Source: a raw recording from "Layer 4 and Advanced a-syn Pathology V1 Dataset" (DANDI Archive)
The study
Alpha-synuclein preformed fibrils, which seed Lewy-like aggregates, were injected into mouse primary visual cortex (V1), and neuronal calcium was imaged there in vivo: in layer 4 (Scnn1a-Cre:GCaMP8s mice, 3-6 months after injection) and at an advanced stage (Thy1-jRGECO1a mice, 11-13 months).

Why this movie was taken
It is one of many runs collected to follow V1 activity. Live Scnn1a-Cre:GCaMP8s mouse 1085, 6 months after injection; whether it received fibrils or was a control is not stated. The run is labelled DG, read as drifting gratings; stimulus times are not stored. GCaMP8s, mainly in layer 4 excitatory neurons, brightens when they fire; it does not label aggregates. Left: two-photon fluorescence, fixed contrast. Right: same field, dF/F above each pixel's 30th percentile in this clip, 0% (black) to +68% (white); fine speckle is noise, embossed edges are tissue motion. Imaged at 10 Hz; 4 raw frames averaged per frame (0.4 s); 150 frames, 0-59.6 s, excerpted from mid-run (raw frames 535-1134 of 1500). Rigidly aligned, smoothed, downsized; bleaching uncorrected. Scale not recorded; the picture may be rotated or mirrored.

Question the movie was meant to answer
Which cells, if any, change in fluorescence during the visual stimulation run, when, and are any changes shared across the field?

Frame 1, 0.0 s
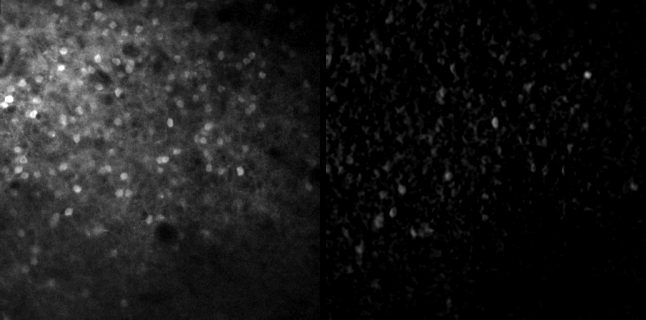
Layer 4 excitatory neurons in V1 are the main cortical entry point for thalamic visual input. They relay it to layer 2/3 and also excite one another, while inhibitory interneurons, unlabelled here, are known to keep their firing brief and sparse. When a labelled cell spikes, calcium enters through voltage-gated channels and binds GCaMP8s, which brightens within tens of milliseconds and fades over a few hundred, so each 0.4 s frame blends several spikes. Drifting gratings should recruit different subsets according to orientation and direction preference. Fibril-seeded alpha-synuclein could disturb that recruitment, but this mouse's treatment is unknown and the sensor cannot show aggregates.

At this moment the population is mostly quiet. Many compact somata sit in a diffuse glow, probably dendrites and axons, and dark, round gaps are probably vessels crossing the plane. Resting brightness is a poor guide to firing, since expression and uneven illumination or depth also set it: the brightest somata are not the ones raised in dF/F. Instead, a few scattered cell-sized spots stand above baseline, including an oval soma mid-field, and probably mark cells firing or still clearing calcium. Elsewhere dF/F is near noise level, with no field-wide rise. Whether a grating is on screen is unknown.

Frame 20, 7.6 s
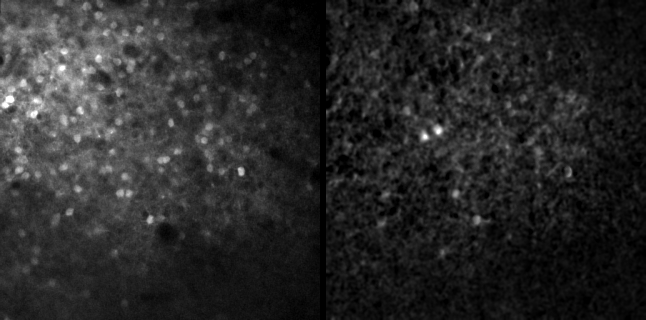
Activity passes between small groups of layer 4 neurons, over brief shared rises that come and go, rather than recruiting the whole population. A soma beside the large dark vessel rises modestly by 2.4 s, jumps at 4.8 s, peaks at 5.2 s and is still above baseline at 7.6 s. That outlasts GCaMP8s decay after one spike, so it probably fired repeatedly. Another soma farther out on the same side of the vessel joins it at 4.4-4.8 s. The oval mid-field soma and a close neighbour are strongest at 6.4 s and near background now, a soma nearer the vessel peaks at 6.8 s, and an adjacent pair has become the strongest signal. These two are not prominent at rest, so baseline brightness does not predict firing.

The neighbours may share thalamic or recurrent input, or similar tuning, but one episode cannot separate these from chance. The first diffuse rise comes at 1.6-2.0 s, broad and strongest toward the dim tissue, and has gone by 2.8 s. Others at 6.4 and 7.6 s are separate, because the field falls back at 7.2 s. The plane holds steady, so summed activity in dendrites and axons is more likely than refocusing. Without stimulus times, none can be tied to a grating.

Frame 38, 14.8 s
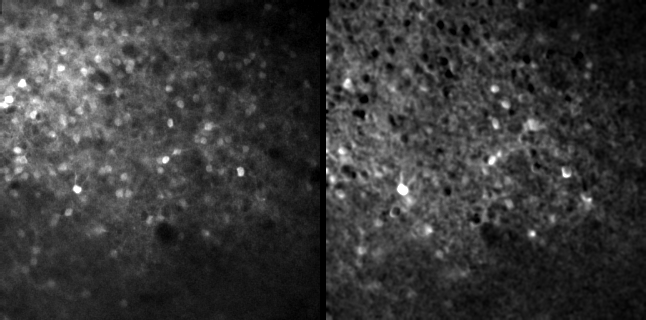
One layer 4 neuron starts a long, repeated response during a shared rise, and later the imaged tissue itself shifts. The adjacent pair has faded by 8.8 s, so its activity was brief. At 10.0-10.4 s a diffuse rise covers most of the field with the plane steady, so activity is a better explanation than refocusing. The lumen of the large vessel, which holds no labelled cells, brightens by the same fraction as nearby tissue (about 16% and 15%), so much of this light probably comes from active tissue above and below the plane. At 10.4 s the soma that was briefly raised at 4.8 s becomes intense, with a long curving process and shorter ones, as expected if calcium enters its dendrites during a burst. A soma in the brighter tissue fires with it. The neuron weakens to 13.2 s, then is intense again from 14.0 s, so it probably fired in repeated bouts.

The widespread rise at 14.8 s is less secure. Smeared edges from 13.6 s show movement, and many somata, including the one beside the large vessel, dim into dark, cell-sized holes while others appear: the plane has moved in depth. The process now visible follows the start of the one at 10.4 s, so it is the neuron's own dendrite. Animal movement could cause the shift, and locomotion also changes layer 4 activity [PMC5030095], so real activity may be mixed in.

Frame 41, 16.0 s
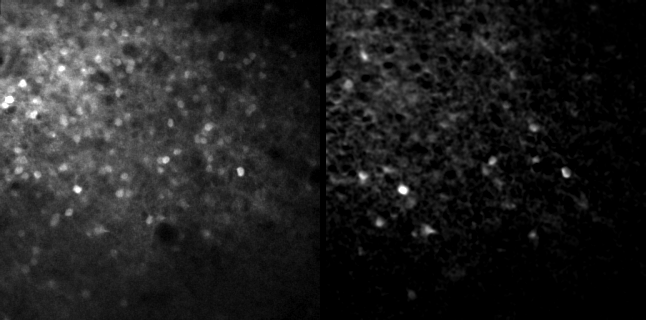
The shared signal collapses while a few layer 4 neurons stay active and the tissue remains displaced, which separates three things that overlapped at 14.8 s. The diffuse rise is still broad at 15.2 s, falls by 15.6 s and is near baseline across much of the field at 16.0 s, with a weak remainder in the brighter tissue. Activity in dendrites and axons could fade this fast with GCaMP8s. Some holes become shallower, but many somata still differ from their usual appearance, so the plane has returned only partly. Refocusing alone is therefore a poor explanation for so complete a collapse.

The strongly responding soma stays intense throughout, supporting sustained firing. Its process is lost by 15.6 s while the soma remains bright. Since the same dendrite lit up at 10.4 s with the plane steady, its loss may reflect faster calcium clearing in a thin process as well as focus. Nearby, a pair brightens most at 15.2 s and another soma at 15.6 s; all have weakened by 16.0 s. Their staggered peaks suggest brief, separate firing around the same episode, perhaps linked to arousal or a stimulus, though residual motion may have shaped them.

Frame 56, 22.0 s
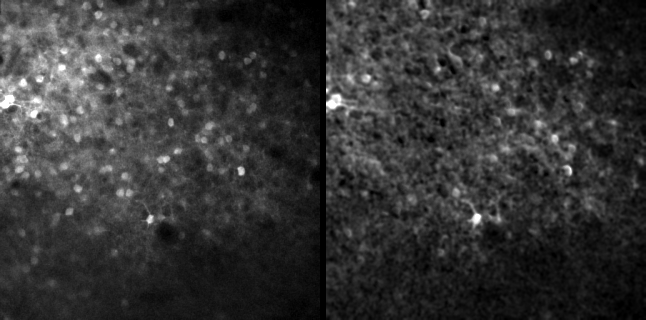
Layer 4 returns to near quiet twice, and each quiet spell ends in another brief field-wide rise. The strongly firing soma weakens by 16.8 s and is faint at 18.0 s, a decline longer than GCaMP8s decay alone, so its firing probably tapered off. A soma on the far side of the large vessel is strongest at 16.8 s, then fades. The pair active at 15.2 s flares again at 19.2 s; one member peaks at 19.6 s and stays bright at 20.0 s after the diffuse signal has gone, which supports real firing.

Tissue movement and the shared signal now separate. The plane stays displaced until about 20.4 s, yet the diffuse signal falls to baseline at 18.0 s, rises at 19.2 s and is gone again at 20.0 s; displacement alone does not produce it. By 20.8 s somata look normal again. At 22.0 s the plane shifts anew as a soma beside the large vessel and a cluster at the field's edge become intense, with processes visible. Strong firing is likely, perhaps with dendritic calcium, but a depth shift could add to it. Counting those near 2, 6-8, 10 and 15 s, shared rises recur roughly every 4 s. Repeated gratings could set such a pace, as could rhythmic arousal, but stimulus times are missing.

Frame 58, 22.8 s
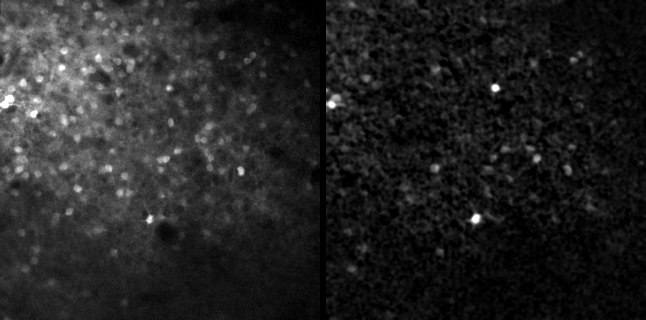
The shared episode subsides and leaves a few strongly active layer 4 neurons, as it did around 16 and 20 s. The diffuse rise is still broad at 22.4 s but has fallen to about a third of its peak by 22.8 s. Fading activity in dendrites and axons, the plane moving back toward its usual depth, or both could produce so fast a drop.

The soma beside the large vessel stays intense after most of the shared signal has gone, so a passing depth shift is now a weaker explanation and repeated firing a stronger one. Its processes are clear at 22.4 s but mostly lost from dF/F by 22.8 s, as expected if they left focus or their calcium cleared sooner. The edge cluster is also still raised, though less extensively.

Another neuron, raised at 22.0 s, becomes intense at 22.4 s and holds as the background falls. It probably began a burst of firing late in the episode, so recruitment was staggered. Shared arousal, local input or chance could explain that timing.

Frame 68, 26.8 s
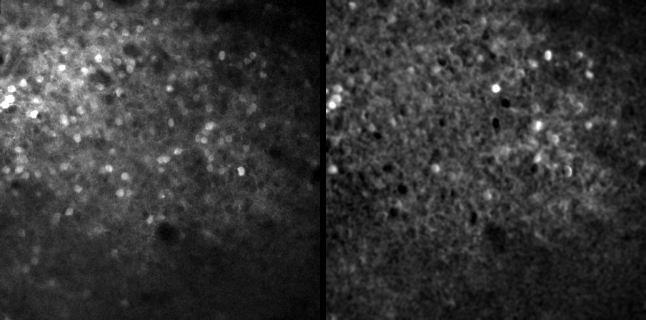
Layer 4 passes through a rise with a local focus, a short quiet spell and then a new shared rise. By 23.6 s the soma beside the large vessel has dropped sharply and the late-recruited neuron has weakened, consistent with their bursts ending. A diffuse rise is then strongest in a patch on one side of the field, weaker elsewhere, and lingers in that patch at 24.0 s while the rest is near baseline. Embossed edges show slight movement, but a compact patch fits local dendritic and axonal activity better than a depth shift, perhaps from shared thalamic or recurrent input.

The edge cluster strengthens by 24.4-24.8 s, before the field-wide signal grows from 25.6 to 26.8 s. Holes deepen with it, and the oval mid-field soma disappears, so the plane has probably moved again. The late-recruited neuron brightens anew even as adjacent cells drop out, and a neuron within the earlier local patch peaks at 25.6 s; both probably fired again. The vessel-side soma is darker than its surroundings, so its silence cannot be judged.

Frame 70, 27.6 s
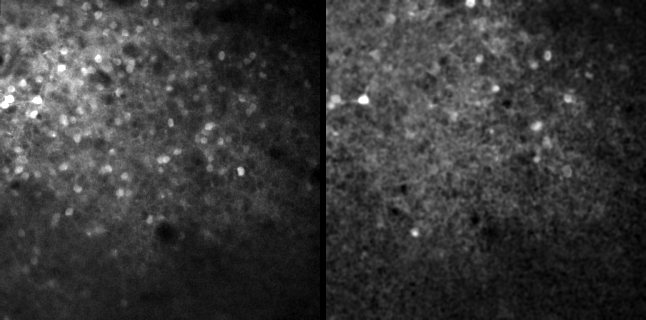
The shared layer 4 signal persists while the tissue settles, and the most active cells change. Most soma-shaped holes become shallower or disappear by 27.6 s, and the oval mid-field soma is visible again, so the plane has largely returned to its usual depth. The diffuse rise nevertheless remains broad, as strong as at 26.8 s. At 16 and 20 s it collapsed while the tissue was still displaced; now it continues after the tissue has settled. The two are separable in both directions, which is better evidence for real activity in dendrites and axons, although incomplete refocusing could still contribute. A silent soma can itself look like a hole when its surroundings brighten, which may explain the few that remain.

A neuron beside the edge cluster, not distinct at 26.8 s, rises at 27.2 s and becomes intense by 27.6 s, with two thin processes visible. It probably began a burst, possibly with calcium entering its dendrites; a process extending toward the cluster does not prove a synaptic connection. Meanwhile the cluster weakens, and the neuron near the oval soma stays bright through 27.2 s before declining. Active cells thus turn over within the shared episode, perhaps through staggered input or different tuning, but no grating can be assigned.

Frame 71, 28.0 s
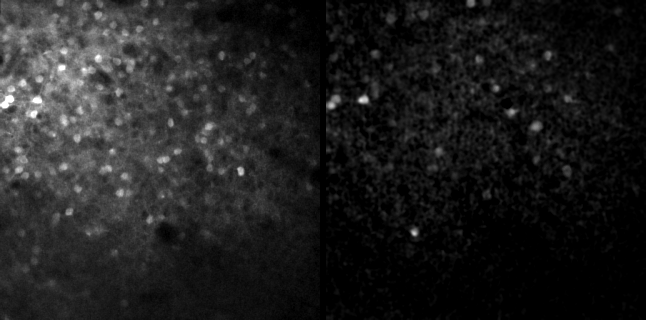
The shared layer 4 signal collapses in one 0.4 s step, leaving a sparse set of neurons still raised. The tissue had largely settled before this and changes little across the step, so refocusing cannot easily explain the drop; summed activity in dendrites and axons ending together is more likely. The last soma-shaped holes vanish as their bright surround goes, as silent cells would.

The neuron that began its burst at 27.2 s remains among the strongest; continued firing or lingering calcium could explain it. Its two processes have almost vanished from dF/F, probably because calcium clears sooner from thin dendrites. The edge cluster and an isolated neuron in the dim tissue near the large vessel hold their signal as the background falls, so their calcium is not simply following the shared rise. That isolated neuron is the member of the earlier pair that fired at 15.2 and 19.6 s. Its responses, including a weak one at 23.6 s, are spaced by about 4 s, close to the pace of the shared rises, so a common repeating drive may recruit it, though not equally each time. Several other somata have weakened.

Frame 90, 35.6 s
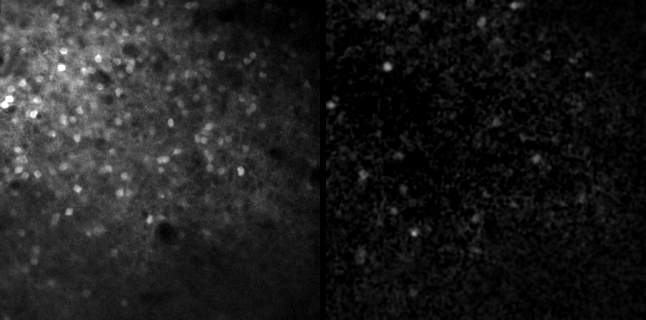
Layer 4 passes activity through single neurons while regional signals come and go, without the large depth shifts that confused earlier episodes. The neuron that burst at 27.2 s has faded by 29.2 s. A soma near the isolated neuron flares at 31.2 s. Another, on the brighter side of the field, becomes intense by 31.6-32.0 s and stays raised at 35.6 s, probably firing repeatedly. The neuron that fired through 10-16 s returns: it is intense at 33.2-34.0 s with a thin process, then dims by 34.4 s. The same dendrite lit up at 10.4 s, and the plane is steady here too, so calcium entering it is more plausible than refocusing. An edge neuron fires at 34.0-34.8 s, also with a process, and the oval mid-field soma peaks at 34.0 s and is near background by 35.6 s.

The diffuse signal is broad at 30.0 s, its strongest in this interval, favours the brighter side at 32.0 s, and is broad again at 34.4 s before fading. Few soma-shaped holes accompany it, favouring dendritic and axonal activity. The isolated neuron in dim tissue is raised near 31.6 and again at 35.6 s, keeping its spacing of about 4 s. That fits a repeating stimulus or internal drive, but no particular grating can be assigned.

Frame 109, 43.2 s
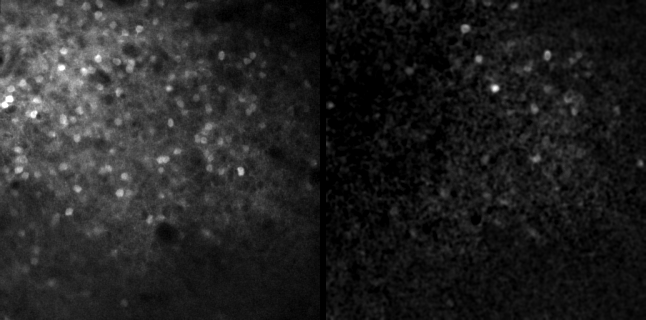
Layer 4 swings from one of its lowest shared signals to a diffuse rise, then shifts activity into a few strongly firing neurons. At 36.8 s almost the whole field sits at or below baseline while somata stay sharply in view. Synchronous quiet in dendrites and axons could do this. A rise returns by 38.0 s, with the oval mid-field soma and a neighbour active, and peaks at 38.4 s, strongest in the dim tissue around and beyond the large vessel and weakest in the brightest tissue. By 39.2 s it is already fading. The plane is steady throughout, so a regional wave of activity is more likely than a shift in focus. The vessel lumen brightens too, so part of the light comes from outside the plane.

As that rise clears, the edge neuron that fired at 34 s becomes intense again at 40.8 s with a long, thin process, probably a dendrite. The soma stays intense to 42.4 s while the process shortens, and both have nearly faded by 43.2 s, consistent with a burst lasting over a second. The neuron recruited late at 22.4 s, and again near 26 s, is not distinct at 40.8 s but intense at 42.0 s and still strong now. A weak diffuse rise now favours the side away from the edge neuron, so the two are not simply coupled.

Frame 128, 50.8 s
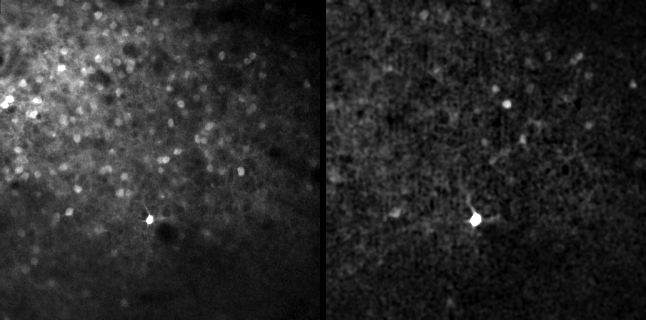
Layer 4 gives one more shared rise, sinks into a quiet spell, and then fires strongly in a single neuron as the next rise begins. The neuron that was strong at 43.2 s weakens by 45.6 s. At 46.0 s a diffuse rise favours the side away from the field's edge cluster, with the plane steady. The oval soma's close neighbour becomes intense in the same frame and peaks at 46.4 s, more than doubling its resting fluorescence. It is still raised at 50.8 s, and even at 48.4 s when almost everything else is at or below baseline, so it probably fired repeatedly through the quiet.

The vessel-side soma begins to rise at 48.8 s, over a second before the shared signal, and jumps to an intense response at 50.0 s as that signal appears. It exceeds the dF/F display range, at least doubles its fluorescence and shows two processes. A high-frequency burst with calcium entering its dendrites is likely. The diffuse rise is broad by 50.8 s; a few somata look dimmer, but most keep their usual appearance, so little of it needs a depth shift. These rises keep the pace of about 4 s seen earlier. One cell's lead does not show that it drives the population; a repeating stimulus, other shared input or arousal could recruit both.

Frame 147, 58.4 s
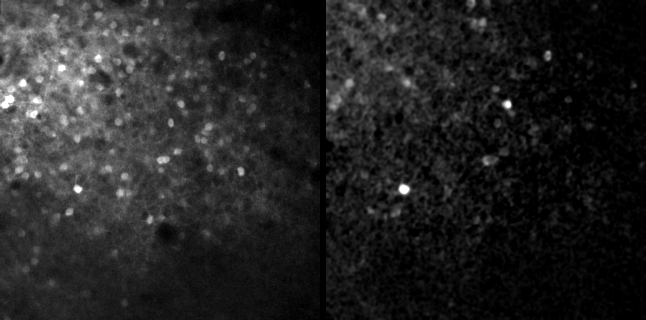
Layer 4 drops into near silence twice, at 52.0-52.8 and 55.6-56.4 s, while a few neurons keep firing and the lead passes between them. The vessel-side soma remains intense at 52.0 s after its processes and the diffuse signal have gone. It weakens by 52.8 s, is strong again at 54.4-54.8 s and near background by 58.4 s, suggesting at least two bouts. The shared signal is already back at 53.2 s, so this neuron does not consistently lead the population.

The neuron that fired at 10-16 and 33-34 s returns, not distinct at 52.0 s and intense by 53.2 s. At 53.6 s its long curving dendrite lights up along the same path as at 10.4 s, as expected of calcium filling one cell's arbor during a burst. It stays raised even through the 56.0 s lull, probably by repeated firing. The oval soma's neighbour fades at 52.0 s but brightens at 52.4 s, while the field is still quiet, then fades around 56.4 s and recovers, so it only partly follows the shared signal.

Diffuse rises at 53.2-54.4 and 57.6-58.0 s favour the brighter tissue and lie about 4 s apart. Embossed edges and dimmed somata show movement at 57.2-58.0 s, so the second is less secure. At 58.4 s a soma between the oval one and the vessel is raised.

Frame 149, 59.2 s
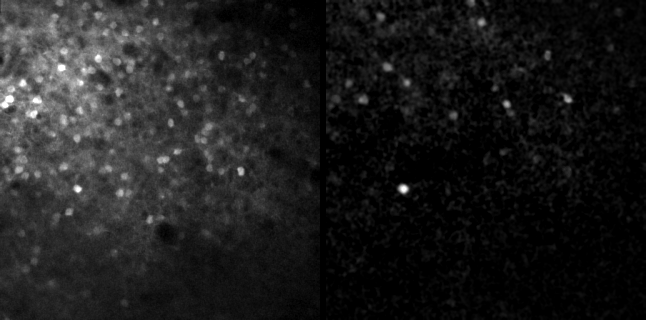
Layer 4 drops its shared signal once more, while a new, scattered set of neurons becomes active. The diffuse rise reaches further into the dimmer tissue at 58.8 s, then falls to or below baseline across much of the field by 59.2 s, leaving a weak remainder mainly in the brighter part. Somata stay in view and the plane is steady, so fading dendritic and axonal activity is the likelier cause of so fast a drop.

The strongest soma stays intense throughout, probably through continued firing. The soma between the oval one and the vessel fades, and one neuron in the brighter tissue peaks at 58.8 s. At least three others, including one on the dimmer side, strengthen by 59.2 s as the background falls, so they are not simply following it. Staggered input or different tuning could explain this.

Across the clip, individual bursts are well supported and some neurons fire repeatedly. Shared rises recur about every 4 s, a pace that tissue movement does not share, although movement confounds some of them. A repeating stimulus would explain that pace best, but no particular grating can be named.

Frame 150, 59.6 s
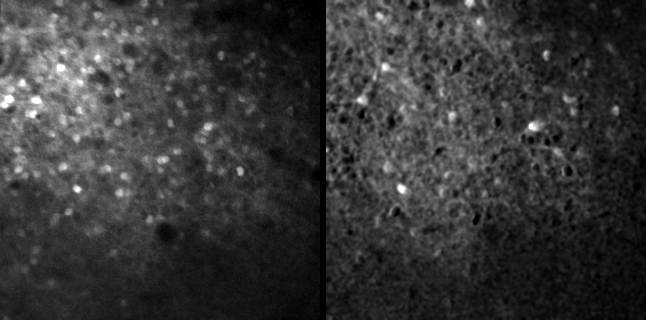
The clip ends with layer 4's shared signal returning in one 0.4 s step, this time with a clear shift of the tissue. Many previously visible somata, including the oval mid-field one, become dark, cell-sized holes. One soma that was strengthening at 59.2 s disappears and another is reduced to a crescent, so the plane has probably moved in depth and their loss cannot be read as silence. The diffuse rise may be mostly newly focused neuropil, real dendritic and axonal activity linked to movement or arousal, or both.

The strongest soma stays intense through the shift, and two others in the brighter tissue remain raised, supporting continued firing. A thin process now lies between those two, probably a dendrite brought into focus; it does not show that they are connected. A soma near the middle of the field, not distinct at 59.2 s, becomes intense. The same soma was raised at 14.0-15.2 s, when the plane was also displaced, so refocusing is a strong candidate. Its response is larger now, however, and with no later frames a burst cannot be excluded.

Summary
Layer 4 excitatory neurons receive thalamic input and excite one another. Spiking admits calcium, which GCaMP8s reports. In this clip a sparse, changing set of neurons was active against a diffuse signal, probably from dendrites and axons in and around the plane, that rose and fell. Broad rises came near 2.0, 6.4-7.6, 10.0, 14.8-15.2, 19.2, 22.0, 26-27.6, 30.0, 34.4, 38.4, 46.0, 50.8, 53.2-54.4, 57.6 and 59.6 s, separated by lulls such as 18.0, 36.8, 48.4 and 52.0 s. They recur about every 4 s. Several neurons were recruited again and again. One fired at 10.4-16.8, 33-34 and from 53.2 s to the end, its dendrite lighting up each time. A soma beside the large vessel fired at 4.8-5.6, 22.0-22.8 and 50.0-54.8 s. Neurons often stayed bright after the shared signal collapsed, as at 22.8, 28.0 and 52.0 s, so they probably fired repeatedly. Tissue shifts accompanied the rises at 14.8, 19.2, 22.0, 26.8, 57.6 and 59.6 s, but the plane stayed displaced while the signal collapsed at 18 and 20 s, and was steady at 10.0, 30.0, 38.4 and 46.0 s.

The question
The movie answers much of it. Individual neurons clearly change: the two above, an edge neuron at 22, 34 and 40.8-42.4 s, a neuron at 22.4, 26.4 and 42.0-42.8 s, the oval soma's neighbour from 46.0 s, and a neuron beside the edge cluster at 27.2-28.0 s. Most labelled cells show no clear response at any one moment. Changes are also shared across much of the field, with a significant rhythm of 3.97 s that tissue movement does not follow. Somata corrected for nearby light share it weakly. Two other grating runs of this mouse, at 3 and 6 months, show nearly the same period (3.96 s), and crests in all three fall within about 0.6 s of one another relative to run start. A spontaneous run and grating runs of two other mice show no significant 4 s rhythm. The likeliest reading is that repeating gratings pace part of the activity, but without stimulus times no response can be given an orientation. Shared rises of similar size and abruptness also occur in the spontaneous run, so a single rise is not proof of a stimulus. Without treatment information, nothing can be assigned to alpha-synuclein.

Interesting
First, a neuron in the dim tissue near the large vessel peaks at 15.2, 19.6, 23.6, 28.0, 31.6 and 35.6 s, with varying strength, keeping the pace of about 4 s. It may respond to every presentation, scaled by orientation. Confidence is moderate. Aligning many trials to stimulus onset and orientation would test it.

Second, the diffuse signal is regional: one side at 23.6 s, the vessel side at 38.4 s, the opposite side from the edge cluster at 46.0 s. This could be local thalamic or recurrent drive, perhaps retinotopic. The vessel lumen and many resting somata brighten by nearly the same fraction as the tissue between them, so out-of-plane light contributes and a shared rise should not be counted as firing of every cell. Retinotopic mapping and imaging of labelled thalamic axons would test it.

Third, a few neurons burst strongly in long bouts that do not follow the 4 s pace, the vessel-side soma and the neuron of 10.4 and 53.2 s among them. Arousal, locomotion, strong tuning or unusual excitability could explain them; the cause is unknown. Running and pupil records, depth correction with a calcium-insensitive fluorophore, and later staining for phosphorylated alpha-synuclein in the same cells would separate these.

